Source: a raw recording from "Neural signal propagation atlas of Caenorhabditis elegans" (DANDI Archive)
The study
The authors activate head neurons one at a time with light in immobilized, awake C. elegans while imaging calcium across the head, to measure how activity passes between neurons and compare this with the anatomical wiring.

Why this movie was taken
It is one excerpt of many long recordings made for the atlas, not chosen for what it shows, and may be uneventful. Young adult, wild-type background (AML462), with nuclear GCaMP6s (brighter with more calcium) and the light-activated actuator GUR-3/PRDX-2 throughout the neurons. Small spots are neuronal nuclei; much larger blobs are probably not neurons. Left: fluorescence, fixed contrast. Right: dF/F against the first 7 s, orange up, blue down, saturating at ±80%, each frame averaged with the one before. Two-photon pulses: aimed at ASHL, 7.6 to 8.1 s (46% from left, 54% from top of each panel); at an unidentified neuron, 39.2 to 39.7 s (36%, 73%). A ring marks the aim from 3 s before, red during the pulse. Spinning-disk confocal, 2 volumes/s, 0 to 58.99 s; maximum projection of about 25 planes, so nuclei at different depths can overlap. No motion or bleaching correction: movement gives paired orange and blue edges, and a flash only during a pulse can be artefact. Scale not recorded; view may be rotated or mirrored.

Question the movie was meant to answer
Does calcium change in the targeted neuron or in other neurons around each pulse, and if so where, in which direction and when?

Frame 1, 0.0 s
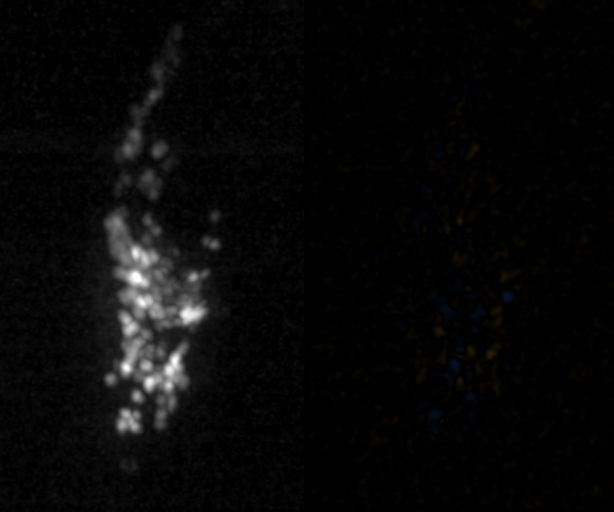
The head nervous system of *C. elegans* is at rest but awake here. Its neurons are packed into ganglia around the nerve ring, the neuropil where most head synapses form. Nuclear GCaMP6s shows their nuclei as a dense cluster, with a sparser file of dimmer nuclei leading away from one end; which end faces the nose is not certain from this view. Brightness differs from cell to cell, but this reflects expression level, depth and overlap as well as calcium.

Worm neurons mostly signal with graded voltage changes. Depolarization opens calcium channels, and the activity passes on through chemical synapses, gap junctions and neuropeptides. Nuclear calcium follows this with some delay. The experiment will drive ASHL, a nociceptor in the dense cluster, through GUR-3/PRDX-2. From other work, ASH releases glutamate onto interneurons including AVA, AVD and AIB and promotes escape reversals, so a response could spread to these cells or remain local.

No pulse has been given yet. The dF/F map holds only faint, scattered rises and falls, including a small dip in one spot at the cluster's edge. That fits weak spontaneous activity mixed with noise, with no coordinated calcium event. Because this moment lies within the 7 s reference period, small deviations are expected.

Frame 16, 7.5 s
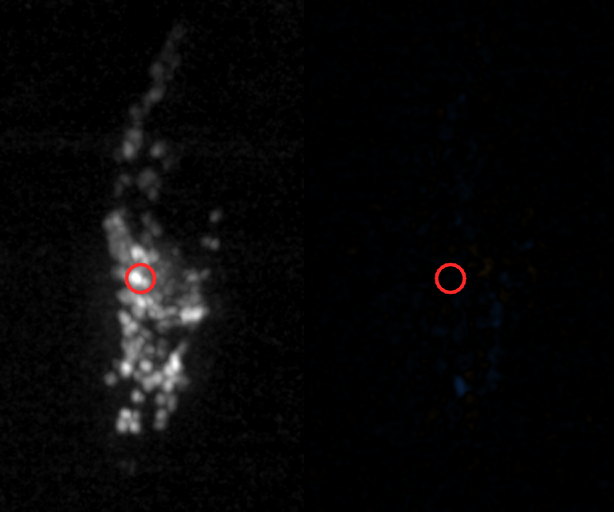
The head network stays quiet up to the start of the pulse, and ASHL shows no calcium change yet. Its nucleus matches its resting level, with no rise inside the aim marker as stimulation begins. This does not mean the pulse has failed. Only its first moments could be captured here, GUR-3/PRDX-2 must first depolarize the cell, nuclear calcium lags behind, and averaging with the preceding frame dilutes a new signal.

One neuron at the far end of the cluster from the dim file drifts on its own. Its GCaMP6s is slightly raised at 2.5 s, then below baseline by 6.0 s and lower still at 7.5 s. Because the fall began before the pulse, it is probably spontaneous, perhaps a slow repolarization, and should not be counted as ASHL-evoked inhibition. The fainter dimming along one flank could be slight movement. The early dip at the cluster's edge faded by 2.5 s, so it was only a transient fluctuation.

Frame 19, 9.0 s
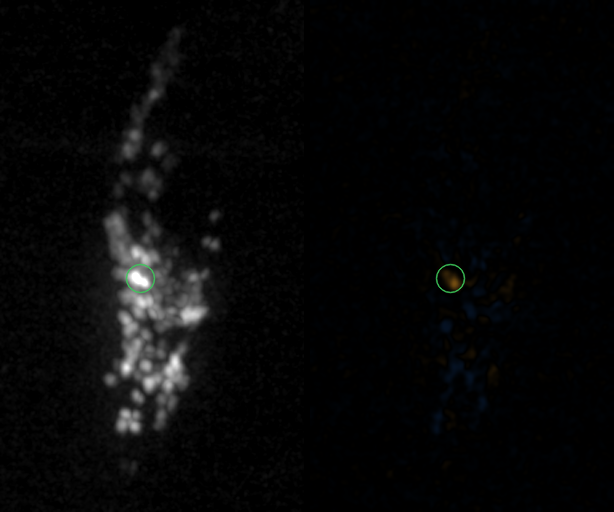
ASHL has responded: its nucleus brightens by about half during the pulse, eases to roughly 36% above rest by 8.5 s, and is still raised at 9.0 s, about a second after the light ended. The first frame probably includes some light artefact, since targets in most other recordings of this dataset also flash for a frame during the pulse, but ASHL's signal does not fall back as a pure flash would. Light probably acts through GUR-3/PRDX-2 to depolarize the cell and open voltage-gated calcium channels, with slow buffering and GCaMP6s kinetics prolonging the signal. The rise is moderate and greatest on the side of the target facing the cluster's interior, where two bright nuclei lie close together or overlap, so a contribution from a neighbour cannot be excluded.

No other neuron shows a clear, sustained response yet. Faint rises beside ASHL were already hinted at as the pulse began and do not settle in one nucleus. By 9.0 s, weak mixed rises and falls across the cluster look more like slight movement than widespread inhibition. The neuron that had drifted down has largely recovered, supporting a spontaneous fluctuation, though the pulse's influence on its recovery is untestable here.

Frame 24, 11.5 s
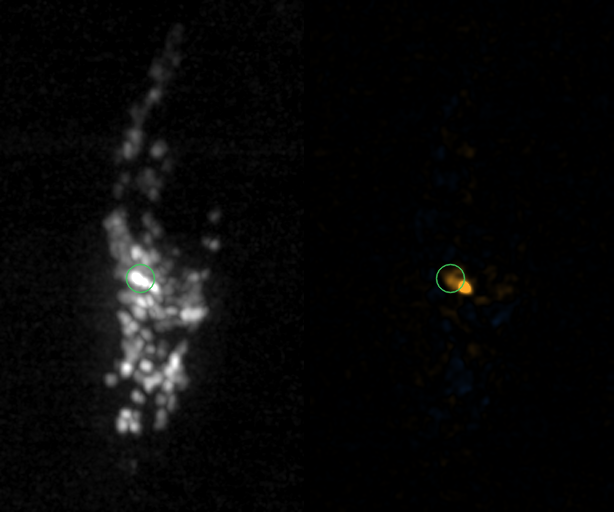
A second neuron has now become active right beside ASHL, on the side facing the cluster's interior. Its calcium begins to climb at about 10.0 to 10.5 s, roughly 2 s after the pulse ended, then rises steeply to more than double its resting signal and exceeds ASHL's own change by 11.5 s. The signal settles in one compact nucleus with no matching dark edge, so movement is an unlikely cause. ASHL stays moderately raised throughout, so its activity long outlasts the light.

The order fits excitation passing from ASHL to a partner through synapses, gap junctions or a relay cell. The partner's identity is unknown, and being adjacent does not show that the two are connected, because worm neurons contact each other mainly in the nerve ring. The delay does not exclude direct stimulation either: in other recordings of this dataset, neurons that were themselves targeted, including ASHL in another worm, began their main rise only about 1 to 3 s after the pulse. Slow GUR-3 activation by light spilling onto this neighbour, or even a slightly misplaced aim, is therefore as plausible as transmission, and a coincidental spontaneous event remains possible. The weak, mixed rises and falls elsewhere show no clear spread or inhibition.

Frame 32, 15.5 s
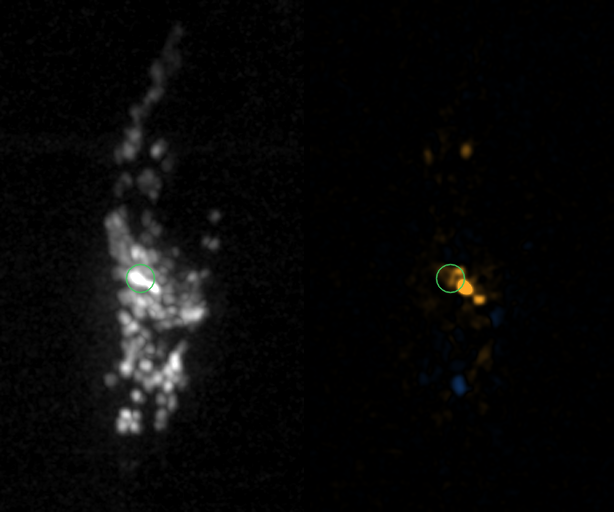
Activity is now held in ASHL and its neighbour and has reached other neurons, so the response is building into a sustained state. A third nucleus, just beyond the partner and deeper in the cluster, starts faintly around 10.5 s, is distinct by 12.0 s and has roughly doubled its signal by 14 s. Another small nucleus, adjoining ASHL away from the partner, rises by about 55% over the same seconds. The partner itself reaches almost three times its resting level. Starts this close together fit graded transmission through relays, slower peptide signalling, or a shared slow GUR-3 activation around the aim, since all these nuclei adjoin.

Farther away, two small nuclei at the base of the dim file brighten gradually. One begins at about 10.5 to 13 s, close to the partner's start, and is up by around 30 to 40% at 15.5 s. It lies far from ASHL, where stray light is unlikely, so it is the better candidate for a response carried by the network, although coincidence is possible in one trial. The neuron toward the opposite end that drifted down before the pulse dims again, unevenly, and is about 30% below its resting level. The dimming is compact and unpaired, so probably this is reduced calcium rather than movement, but a decline that began before the light is more likely spontaneous than downstream inhibition.

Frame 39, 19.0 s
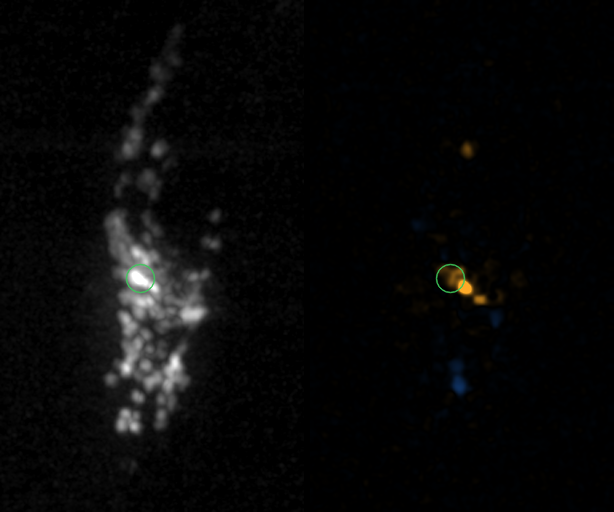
The response around ASHL has stopped spreading and is near its peak, with the first signs of relaxing. ASHL stays moderately raised and its neighbour strongly raised more than 10 s after the pulse, though the neighbour dips for the first time at 19.0 s; the third nucleus peaks at about 16.5 s and then weakens, remaining well above baseline at 19.0 s. Calcium clearance, adaptation and remaining input probably shape each cell's decay. The persistence in ASHL and its neighbour could reflect continued synaptic or peptide drive, a depolarized plateau, or lingering GUR-3/PRDX-2 activity; calcium alone cannot separate these.

The two nuclei at the base of the dim file now diverge: one returns to baseline by about 18.0 s while the other keeps rising, to roughly 45% above rest. A response shared by the pair is therefore unlikely, but the second cell's climb alongside the partner keeps it a possible follower. The dimmed neuron toward the cluster's far end sinks further, to about 40% below rest, continuing its uneven decline, evoked or spontaneous. A second dip is convincing beside it only at 19.0 s, when the cluster also seems to shift slightly, so it is not yet clear inhibition.

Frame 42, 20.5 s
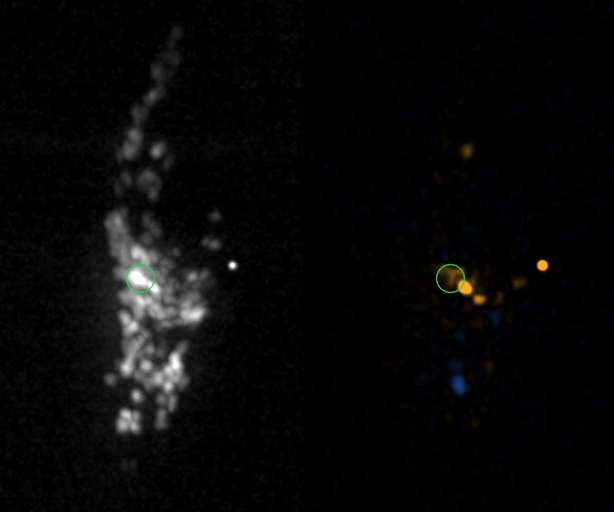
The evoked activity is slowly declining from its peak while still well above rest. About 12 s after the pulse the neighbour's calcium has dropped from nearly three times its resting level to somewhat over twice; the dF/F display saturates below this, which makes the signal look steady. ASHL is only slightly below its maximum, and the third nucleus, after weakening, holds at about twice its resting signal. Clearance is thus beginning to outrun calcium entry, at least in the neighbour. Ongoing synaptic or peptide drive, a depolarized plateau, or lingering GUR-3 activity could keep the decline slow.

The dimmed neuron toward the cluster's far end remains low. The dip beside it comes and goes between successive depth sweeps, so its apparent fading at 20.5 s says little about calcium. On the flank opposite ASHL, one nucleus shows a weak rise that becomes slightly more distinct. A paired rise and fall just beyond the third nucleus suggests slight displacement, so this weak signal is only tentative.

The intense spot outside the cluster at 20.5 s has no nucleus beneath it beforehand and no gradual onset, so it is probably a detector event rather than a neuron firing.

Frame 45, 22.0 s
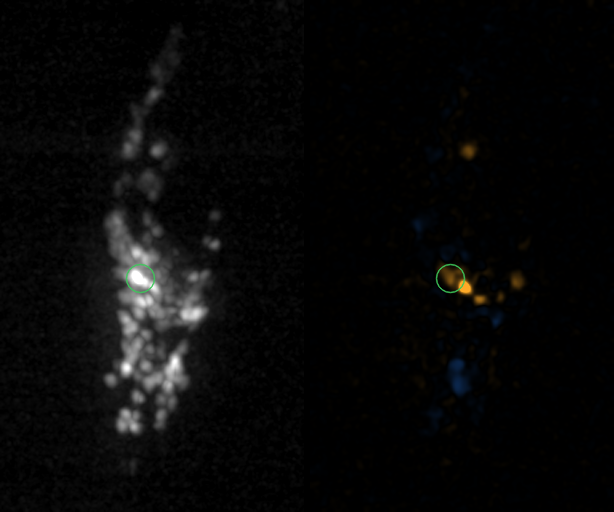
A fourth neuron, on the flank opposite ASHL, now appears to be activating slowly. Its weak rise, which began around 18 s, strengthens from 21.0 to 22.0 s and stays compact with no matching fall beside it, so the signal I called tentative is now more likely real calcium. The nucleus is very dim at rest and has more than doubled its own signal. Starting more than 10 s after the pulse, it could reflect a slow polysynaptic or peptide effect, but spontaneous activity is equally plausible. Its distance from ASHL makes stray stimulation less likely than for the adjoining cells.

ASHL, its neighbour and the third neuron all stay raised, but the neighbour has lost about a third of its peak and ASHL has eased slightly, so the response is in slow decline rather than on a plateau. The nucleus at the base of the dim file stays raised by nearly half. Toward the cluster's far end, the dip beside the dimmed neuron is visible again and averages about a fifth below rest, so a second cell there probably loses calcium gradually. Faint falls along the other flank suggest slight movement, leaving inhibition unproven.

The bright spot outside the cluster is gone from the fluorescence by 21.0 s, supporting a detector event; frame averaging explains its brief dF/F echo.

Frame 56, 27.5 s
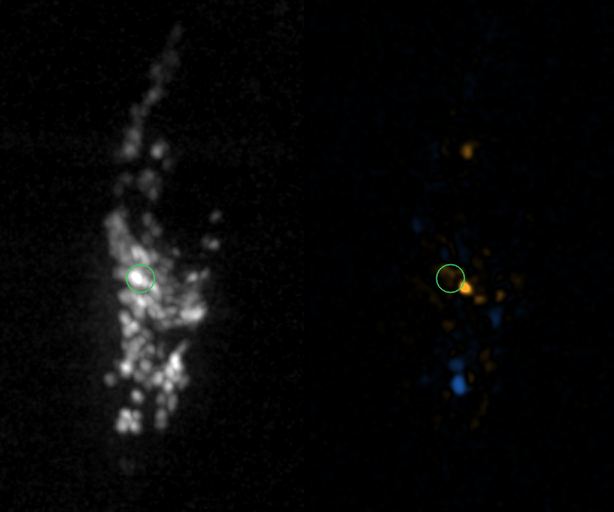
The evoked response is now relaxing in all of its cells together. By 24 to 26 s the partner, the third nucleus and the small nucleus adjoining ASHL have fallen to about half of their peaks or less, and ASHL, which eased from about 20 s, is near half by 26 to 27.5 s, almost 20 s after the pulse. The partner still looks strongly raised only because it started from a far larger rise, so there is no need to suppose an independent plateau in it. A common time course fits shared fading drive, or similar repolarization and clearance after direct light activation. The nucleus at the base of the dim file is the exception and stays raised by about 40%.

The fourth neuron, on the opposite flank, peaks near 23 s and has lost more than half of its rise by 27.5 s. Its late, brief rise fits a spontaneous fluctuation at least as well as delayed signalling from ASHL. A separate nucleus close to it, nearer the third nucleus, is now weakly but clearly raised.

Toward the cluster's far end, the dimmed neuron falls further, to a little over half of its resting signal, and its neighbour sinks to about a quarter below rest. This strengthens the case for truly reduced calcium, but the gradual course still does not tie it to the pulse.

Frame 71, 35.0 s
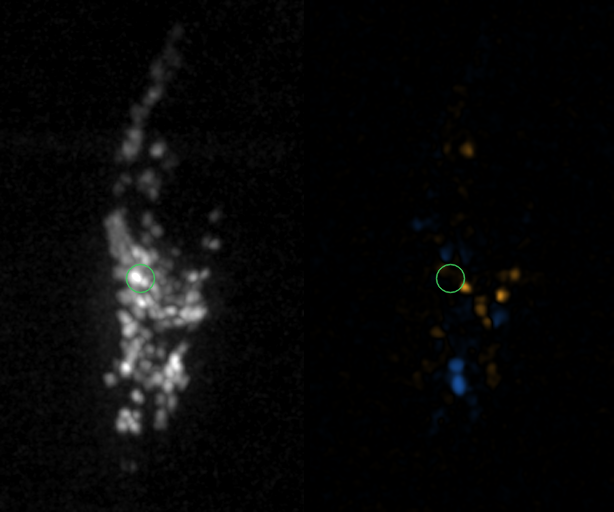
The evoked response is dying away. The partner beside ASHL, which has been declining since about 19 s, is down to roughly 40% above rest at 35.0 s, under a quarter of its peak. Fading input, repolarization and slow calcium clearance could each contribute. ASHL keeps a faint rise until about 34 s and is near baseline at 35.0 s, and the third nucleus keeps only a weak remnant. The nucleus at the base of the dim file is still raised by about a third.

Different cells now carry activity. On the flank opposite ASHL, the nucleus that was weakly raised at 27.5 s climbs gradually to 35.0 s. It is not the fourth neuron, which lies farther out and has nearly returned to rest. More than 25 s after the pulse, this is probably spontaneous. The bright nucleus beside it is about 20 to 25% below its starting level, so some displacement remains possible. Deeper in the cluster, a rise begins at about 32.5 s and flickers between successive depth sweeps, so it remains tentative.

Toward the far end, the dimmed neuron stays low and its neighbour's dip, though variable, is clearer. The second pulse will therefore meet a network not at rest.

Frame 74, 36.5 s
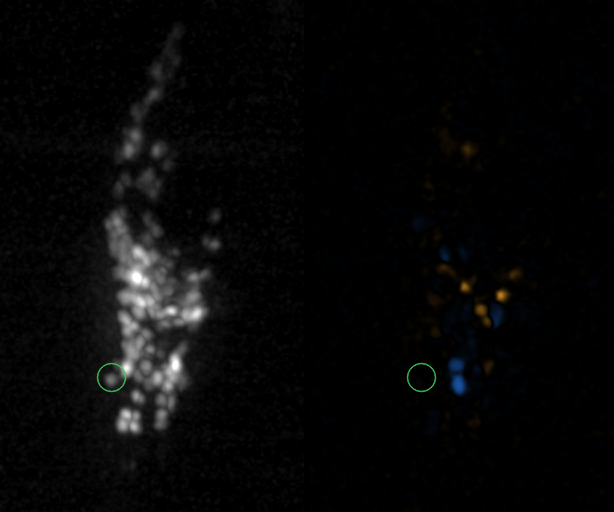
The network holds an unevenly active state ahead of the second pulse. The next target, a dim nucleus standing apart at the cluster's edge toward the far end, is near its resting calcium, so any later rise there should be easy to recognize. Its relative isolation also makes a neighbour's signal less likely to be mistaken for its own than it was for ASHL, although depth overlap cannot be excluded.

ASHL stays near baseline, and its partner keeps fading slowly but remains about 30% above rest, the tail of the first response. The nucleus on the opposite flank holds its rise. The deeper rise I called tentative persists as a compact signal through 36.5 s, making real activity more likely, although the fall beside it still allows some displacement.

The two dimmed neurons near the new target stay low. Any further drop there would have to be judged against this existing reduction.

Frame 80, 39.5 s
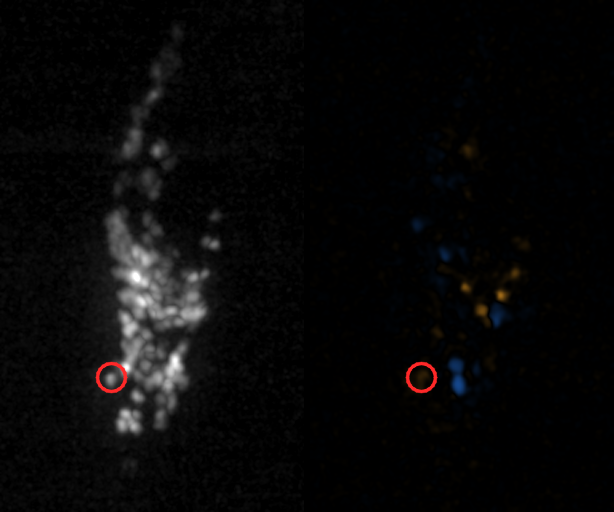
The second target brightens during its pulse, but this cannot yet be read as a calcium response. Its nucleus is about 45% above its preceding level at 39.5 s, well beyond the 5 to 12% wobble it showed over the previous two seconds, and a faint rise fills the aim marker. If some of it is real, it is the first calcium entry after GUR-3/PRDX-2 depolarizes the cell. A light artefact is the likelier reading until the signal outlasts the pulse, as ASHL's did: in other recordings of this dataset targeted nuclei often flash for a frame during the pulse, and the flash itself does not predict a lasting response.

The rest of the network carries its earlier state into the pulse. ASHL's partner stays weakly raised and the active nucleus on the opposite flank more strongly so, and the deeper nucleus flickers but persists, with the same fall beside it. The two dimmed neurons near the target are steadily low and do not change as the pulse arrives, so no other neuron shows a response to it yet.

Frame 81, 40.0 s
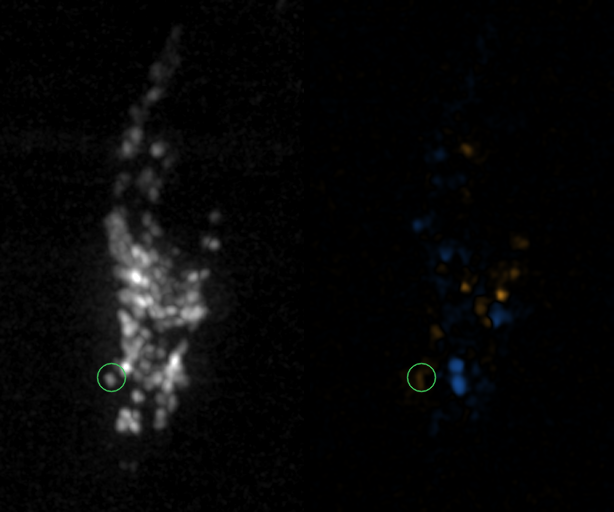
The second target still shows no convincing response just after its pulse. A faint rise remains in the aim marker at 40.0 s, but the nucleus itself looks slightly dimmer than during the light and a little displaced. Because dF/F averages in the frame taken during the pulse, the remaining signal could be carried over from it. ASHL was already clearly raised at the comparable moment, so this neuron has either been driven more weakly, gains calcium more slowly, or only produced a light artefact.

Faint falls now appear across much of the cluster, and the deeper active nucleus breaks into mixed rise and fall. This points to a small shift of the head rather than network-wide inhibition. ASHL's partner stays weakly to moderately raised and the nucleus on the opposite flank stays active, while the two dimmed neurons near the target remain low as before. No other neuron yet shows a response attributable to this pulse.

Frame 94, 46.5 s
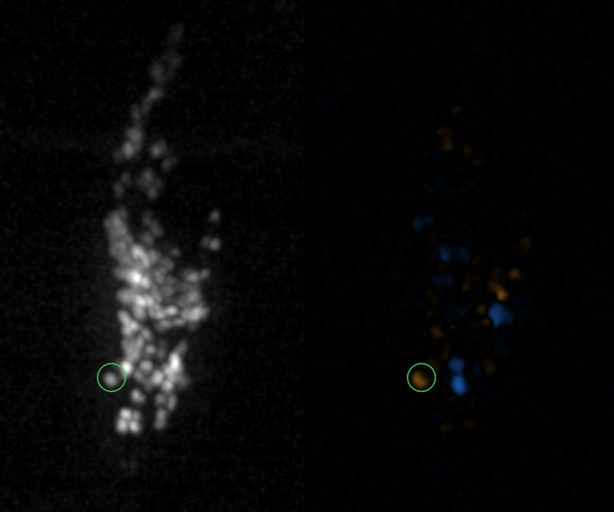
The second target now gains calcium, but late. Its nucleus is near baseline from 40.0 to 43.0 s, so the brightening during the pulse did not last and was probably artefact. A weak rise then appears at about 43.5 to 44.5 s and becomes clear by 46.5 s, about 7 s after the light ended, at roughly 35 to 40% above its pre-pulse level. It fills the nucleus, which itself brightens, with no matching fall beside it, so displacement is an unlikely cause. Slow GUR-3/PRDX-2 signalling could depolarize the cell this late: in another worm of the dataset a targeted ASHL began to rise only about 3 s after its pulse and took some 10 s to peak. Delayed network input or spontaneous activity is also plausible.

ASHL's partner fades almost to baseline, finally ending the first response. The deeper active nucleus also fades, while the one on the opposite flank weakens but stays raised. The bright nucleus beside them, drifting down since early in the recording, now loses calcium signal faster: its core goes from about 30% to more than 50% below its starting level between 39 and 46.5 s. No compensating rise appears next to it, so reduced calcium is likelier than displacement. The steeper fall seems to begin at about 37 s, before the light, so it is probably not evoked. The two dimmed neurons remain low. No other neuron clearly follows the second pulse.

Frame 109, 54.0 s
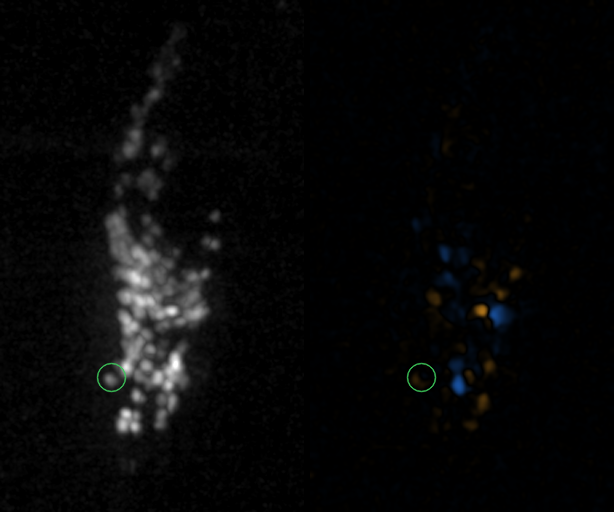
The second target's slow, weak calcium rise passes its peak. It is strongest around 48.5 s, about 9 s after the pulse, and fades nearly to baseline by 54.0 s as the nucleus itself dims. From 50.0 s the signal is a crescent at the nucleus's edge, so slight displacement may shape the pattern, but the whole nucleus, standing alone, loses brightness. Repolarization with calcium clearance would explain the fall, but one late transient cannot separate slow GUR-3/PRDX-2 drive from network input or spontaneous activity.

Deeper in the cluster, the nucleus that faded earlier is active again. Its average level climbs from about 48 s to some 50% above rest at 54.0 s. The abrupt drops on the way alternate with successive depth sweeps, so they reflect sampling of a small nucleus rather than calcium. Because this cell was active before the pulse, its revival is not clearly evoked. Near the cluster's far end, on the flank opposite the target, another nucleus starts to rise at about 49 to 50 s and is up by roughly 40% at 54.0 s. The opposite-flank nucleus weakens, the bright nucleus beside it continues to fall, and the two dimmed neurons stay low, although one has recovered slightly.

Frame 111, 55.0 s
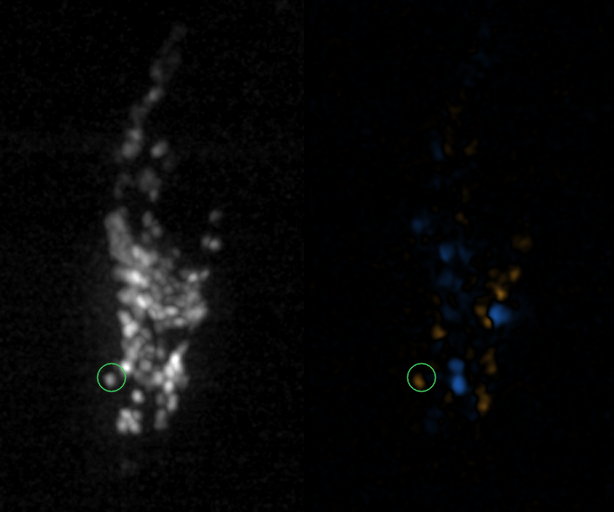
The second target is gaining calcium again about 15 s after its pulse. Its nucleus brightens through 54.5 s and the rise is clear by 55.0 s, with no comparable fall beside it. The rise is off-centre, so a small shift may contribute. This waxing and waning fits fluctuating drive or spontaneous activity better than one evoked transient, though lingering GUR-3/PRDX-2 effects remain possible.

The deeper nucleus seems to lose its strong signal within about a second. GCaMP6s usually decays over several seconds, and this nucleus flickers with alternate depth sweeps, so the sudden loss, like the peak at 54.0 s, is mostly sampling; averaged over sweeps, the cell remains raised.

The nucleus near the far end, on the flank opposite the target, stays raised, and the two dimmed neurons stay low. ASHL's region is about 10% below baseline, but so are other parts of the cluster, so movement or bleaching explains this as well as inhibition does.

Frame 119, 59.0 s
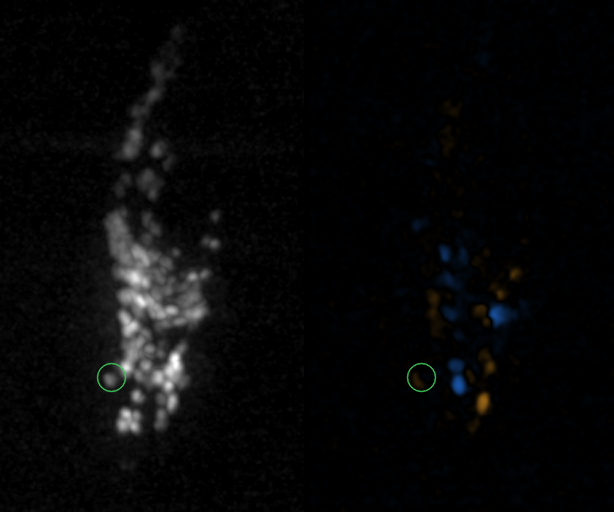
The second target's renewed calcium rise is short-lived. Its nucleus is still bright at 55.5 s, then dims unevenly, leaving only a faint crescent by 59.0 s. This second fading within 20 s of the pulse fits fluctuating activity better than one evoked transient, though the changing crescent leaves some displacement possible.

Another neuron, near the cluster's far end on the flank opposite this target, becomes more active. Its rise, already present at 55.0 s, continues to about 65 to 70% above rest from 57.5 to 59.0 s, compact and with no matching fall immediately beside it. Having begun some 10 s after the pulse, it is probably spontaneous or a slow network effect. Weaker rises along the target's flank, beside falls further inside, could be movement. The bright nucleus on the flank opposite ASHL levels off at around half of its starting signal, and the two dimmed neurons stay low.

Overall, the clearest evoked event remains ASHL's prompt rise, followed about 2 s after its pulse by a larger rise in its neighbour and then the third nucleus, with one distant nucleus at the base of the dim file rising over the same period. The second pulse gives no comparably convincing response, and neither pulse shows inhibition clearly linked to it.

